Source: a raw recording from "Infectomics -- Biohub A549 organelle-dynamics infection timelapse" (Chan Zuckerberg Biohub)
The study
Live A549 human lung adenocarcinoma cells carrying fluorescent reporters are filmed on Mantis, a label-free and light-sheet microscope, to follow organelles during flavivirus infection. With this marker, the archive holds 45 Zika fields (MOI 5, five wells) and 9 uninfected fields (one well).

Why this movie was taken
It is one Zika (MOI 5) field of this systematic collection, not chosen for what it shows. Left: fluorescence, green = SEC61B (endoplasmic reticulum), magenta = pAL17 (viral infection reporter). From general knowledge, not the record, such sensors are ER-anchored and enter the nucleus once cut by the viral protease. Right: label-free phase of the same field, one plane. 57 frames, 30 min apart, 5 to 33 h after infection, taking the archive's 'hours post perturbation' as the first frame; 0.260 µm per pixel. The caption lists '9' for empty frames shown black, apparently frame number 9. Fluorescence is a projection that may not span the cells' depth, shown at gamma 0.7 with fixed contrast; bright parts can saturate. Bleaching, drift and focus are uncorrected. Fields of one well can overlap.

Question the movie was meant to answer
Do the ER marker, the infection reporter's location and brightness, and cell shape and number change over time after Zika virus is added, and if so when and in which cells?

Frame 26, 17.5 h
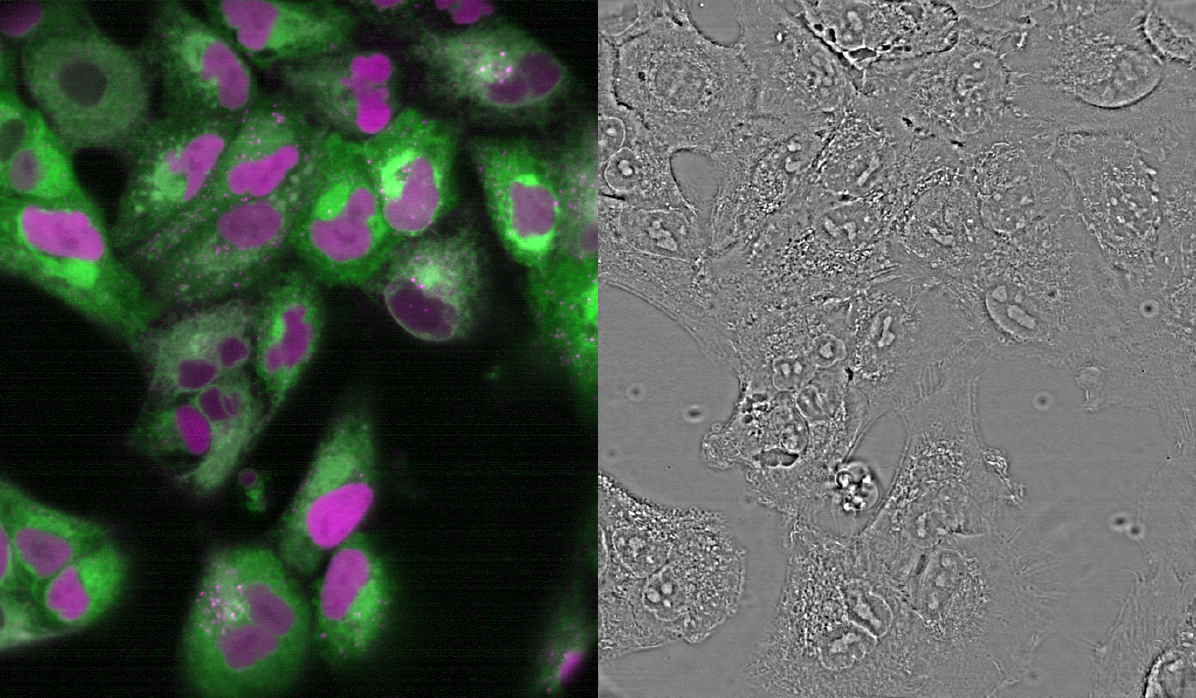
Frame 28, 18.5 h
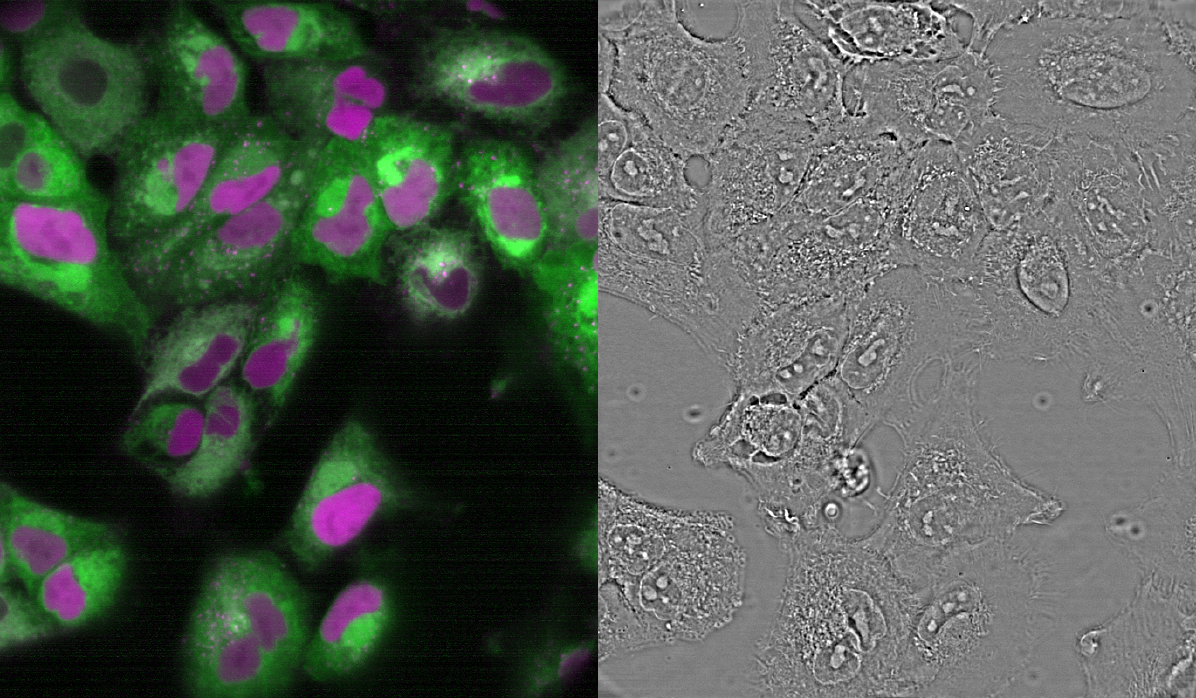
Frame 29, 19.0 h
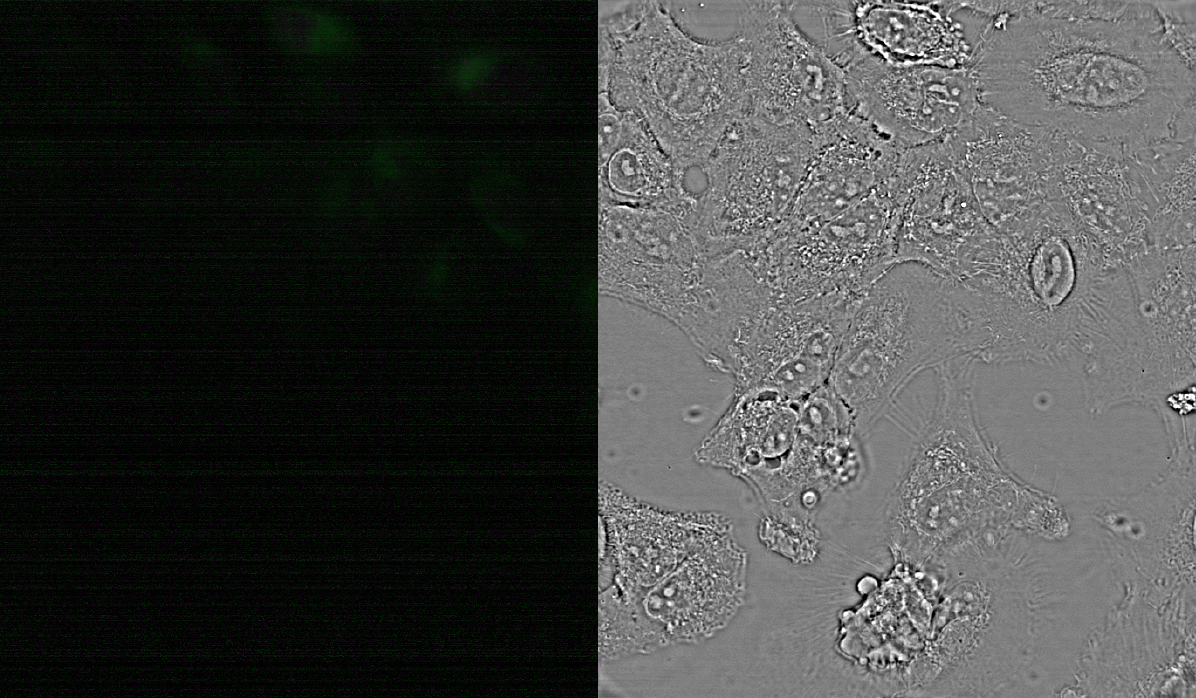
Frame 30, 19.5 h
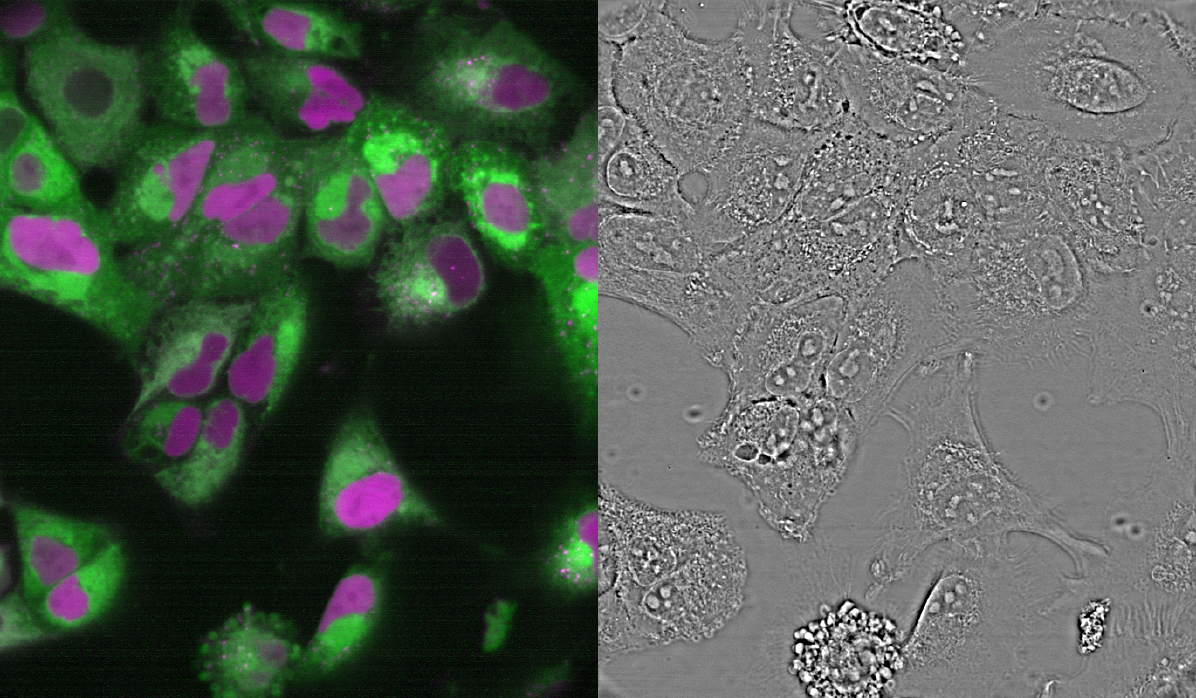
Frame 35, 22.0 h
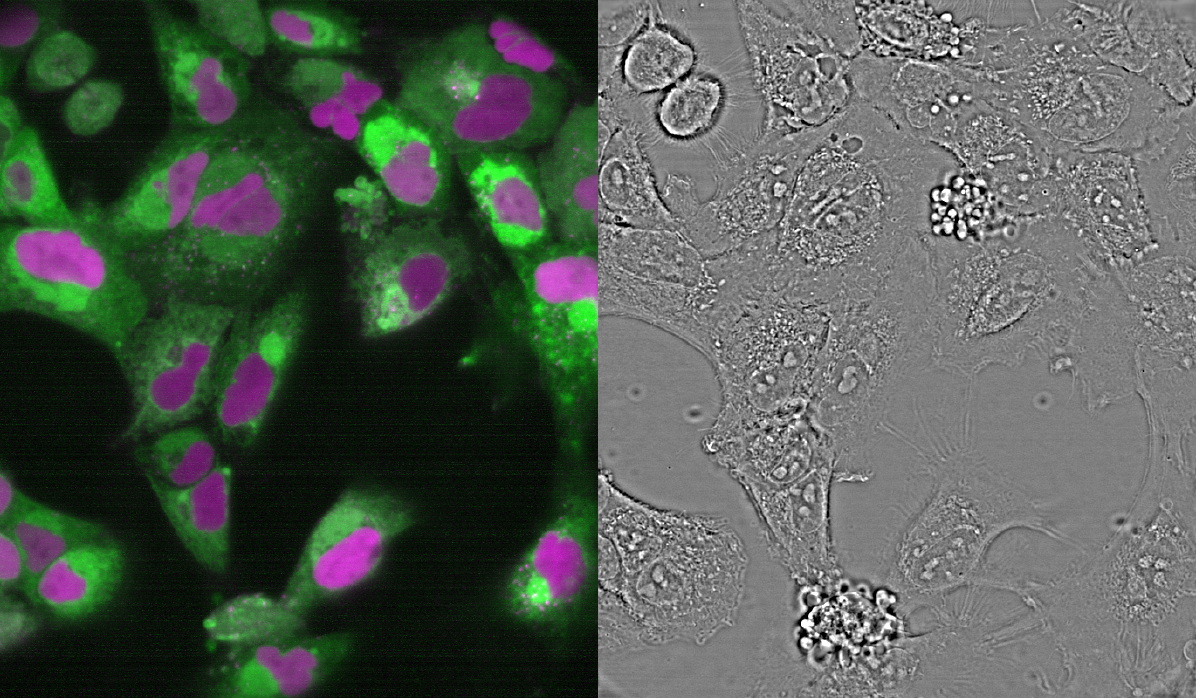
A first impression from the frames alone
Nuclear reporter drains into the cytoplasm hours before death while the nuclear outline persists. Frames: the nucleus is reporter-filled and ER-dented by 14-15 h, and its signal starts to slip by 17.5 h. From 19.5 to 21.5 h it falls towards the cytoplasmic level while the SEC61B rim stays visible and the cell stays spread. At 22.0 h the cell becomes a cluster of blebs. Established: mitosis loses the envelope outline, and apoptosis usually collapses a cell within about an hour, so neither fits a slow leak of over two hours. Inference: the nuclear barrier or import fails in a living infected cell, through pore damage (NS3 is reported to cut nucleoporins) or envelope rupture at the ER-indented site. Other candidates keep their reporter despite stronger deformation, so the dent alone does not explain it.

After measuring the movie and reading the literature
Infected nucleus leaks its reporter before cell death
In one Zika-infected lung cell, the sensor that had filled the nucleus spilled into the rest of the cell while the nucleus kept its outline, 2.5 to 3.5 hours before the cell was seen in blebs; none of about 22 other dying cells measured showed such a spill in the frame before they collapsed.

No test of cause was possible: there is no caspase, lamin or pore marker, and uninfected cells never carry the reporter in the nucleus. What follows rests on one clean cell of about 23 measured deaths in four Zika movies.

The cell is an infected A549 cell whose reporter-filled nucleus is notched by two bright SEC61B patches. Up to 18.5 h its nucleus-to-cytoplasm ratio is about 8-9. At 19.5 h it is 3.4, at 20 h 1.9, then 1.7-1.9 until 21.5 h. The cytoplasm doubles as the nucleus loses 59%. At 22 h the cell is in blebs. The SEC61B rim, lobed outline and nucleoli stay visible and the cell stays attached. Neighbouring nuclei keep their brightness, and green in the nucleus is steady while green in the cytoplasm falls slightly, so bleaching, focus or a thicker cell do not explain it. The projection may not span the cell's depth, so the ratios are not absolute, and the plateau may already mean full mixing. The near-blank frame 29 hides the onset.

The first reader was right about the event, but there is no leak at 17.5 h, and the fall is fast and then flat rather than a slow drain.

Some measurements do not fit simple redistribution. Total signal falls 22-37%, depending on the region used, and the nucleus had already shrunk and lost 31% of its signal before the leak, with no cytoplasmic rise. Some reporter is therefore lost or degraded too.

Mitosis is unlikely: infected cells that divide in A3 fov6 lose the outline, round up and give two daughters. Nor is this the usual death. In about 22 other deaths the last frame before collapse still has a ratio of about 4-19. Two of them show a mild cytoplasmic rise beforehand, far short of the target. These deaths were chosen by eye from an imperfect search.

A less clean case is in A3 fov6: a very bright, SEC61B-dark, lobed or multinucleate cell fills its spread cytoplasm at frame 33, stays so to frame 38 and has rounded or gone at frame 39. One fragment stays bright, some pixels saturate, the outline is invisible and the cell was not tracked through, so it is not counted.

The best reading, an inference, is early loss of the nuclear barrier in a death programme that was slow to show outside. Such leakiness is described for apoptosis. Viral pore damage and rupture at the dent remain possible but untested. The nearest opened study, also Zika in A549 cells, notes only weakening nuclear signal. Searches found no report of this leak in Zika-infected cells. It is a new instance of a known kind.

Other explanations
1. Virus-specific pore damage by the viral protease (about 15%): Zika lowers TPR, Nup153 and Nup98 (PMC7354628). Against: reporter-positive nuclei, some brighter, stay filled until collapse in about 22 of 22 other deaths. No marker tests it.
2. Envelope rupture at the ER-indented site (about 15%): ER patches notch the nucleus. Against: no plume, herniation or refilling seen at 30-min sampling; several lobed nuclei stay filled until collapse. Untested.
3. Reporter loss by degradation, reduced synthesis or loss from the cell, added to a change in import (about 10%): totals fall 22-37%, and 31% was lost from the nucleus before the leak. Against as sole cause: the cytoplasm doubles.
4. Mitosis or aborted mitosis (about 3%): in A3 fov6 dividing cells lose the nuclear shape, round and give two daughters; the target keeps rim, shape and nucleoli.
5. Focus, bleaching, projection or the blank frame (about 2%): steady neighbours and steady green argue against; the blank frame hides the onset.

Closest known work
Nearest opened: PMC5850402 (passages): A549 cells with a Zika protease reporter (NLS-GFP) filmed every 10 min; more than half of cells die within 16 h of nuclear translocation; nuclear signal may later weaken 'because of decreased expression or stability'. Same: cell line, virus, sensor principle, death after nuclear entry. Different: the passages read do not report return to the cytoplasm before death.
PMC7184752 (review, passages): early nuclear-envelope leakiness and discharge of fluorescent nuclear proteins into the cytosol before apoptotic morphology; same phenomenon, apoptotic stimuli, not Zika.
PMC7354628 (passages): Zika/dengue nucleoporin loss and kidney-shaped nuclei; antibody staining and blots, no single-cell leak before death.
PMC9640912 (abstract only): dengue dual ER/nuclear reporter; leakage not mentioned there.
PMC9773396 (abstract only): parvovirus, nuclear envelope permeability increased late; different virus.
Left as new: one live Zika-infected cell in which the leak, the persisting outline and later blebbing are seen in order.

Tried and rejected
A check used a mask that flooded into the cell after frame 30, so its nuclear totals and ring values there were discarded; a check replaced it. An automated search for nuclei that vanish or dim gave many tracking errors; candidates were picked by eye, so the census is not exhaustive. A3 fov6 events at (535,363), (248,194) and (151,274) are mitoses. B4 fov1 (207,94) and A4 fov2 (158,493) lose signal as the cell collapses, the latter after a mild cytoplasmic rise. Death survey: 25 traces, of which one merged with a neighbour and two pairs tracked the same nucleus, leaving 22; some earlier points in the kept traces also merge (area jumps), so the last frames are the firmer evidence. One of the 22, the binucleate cell at the bottom of B2, has its last good frame an hour before blebs because frame 29 is blank. Frame 29 could not be recovered.

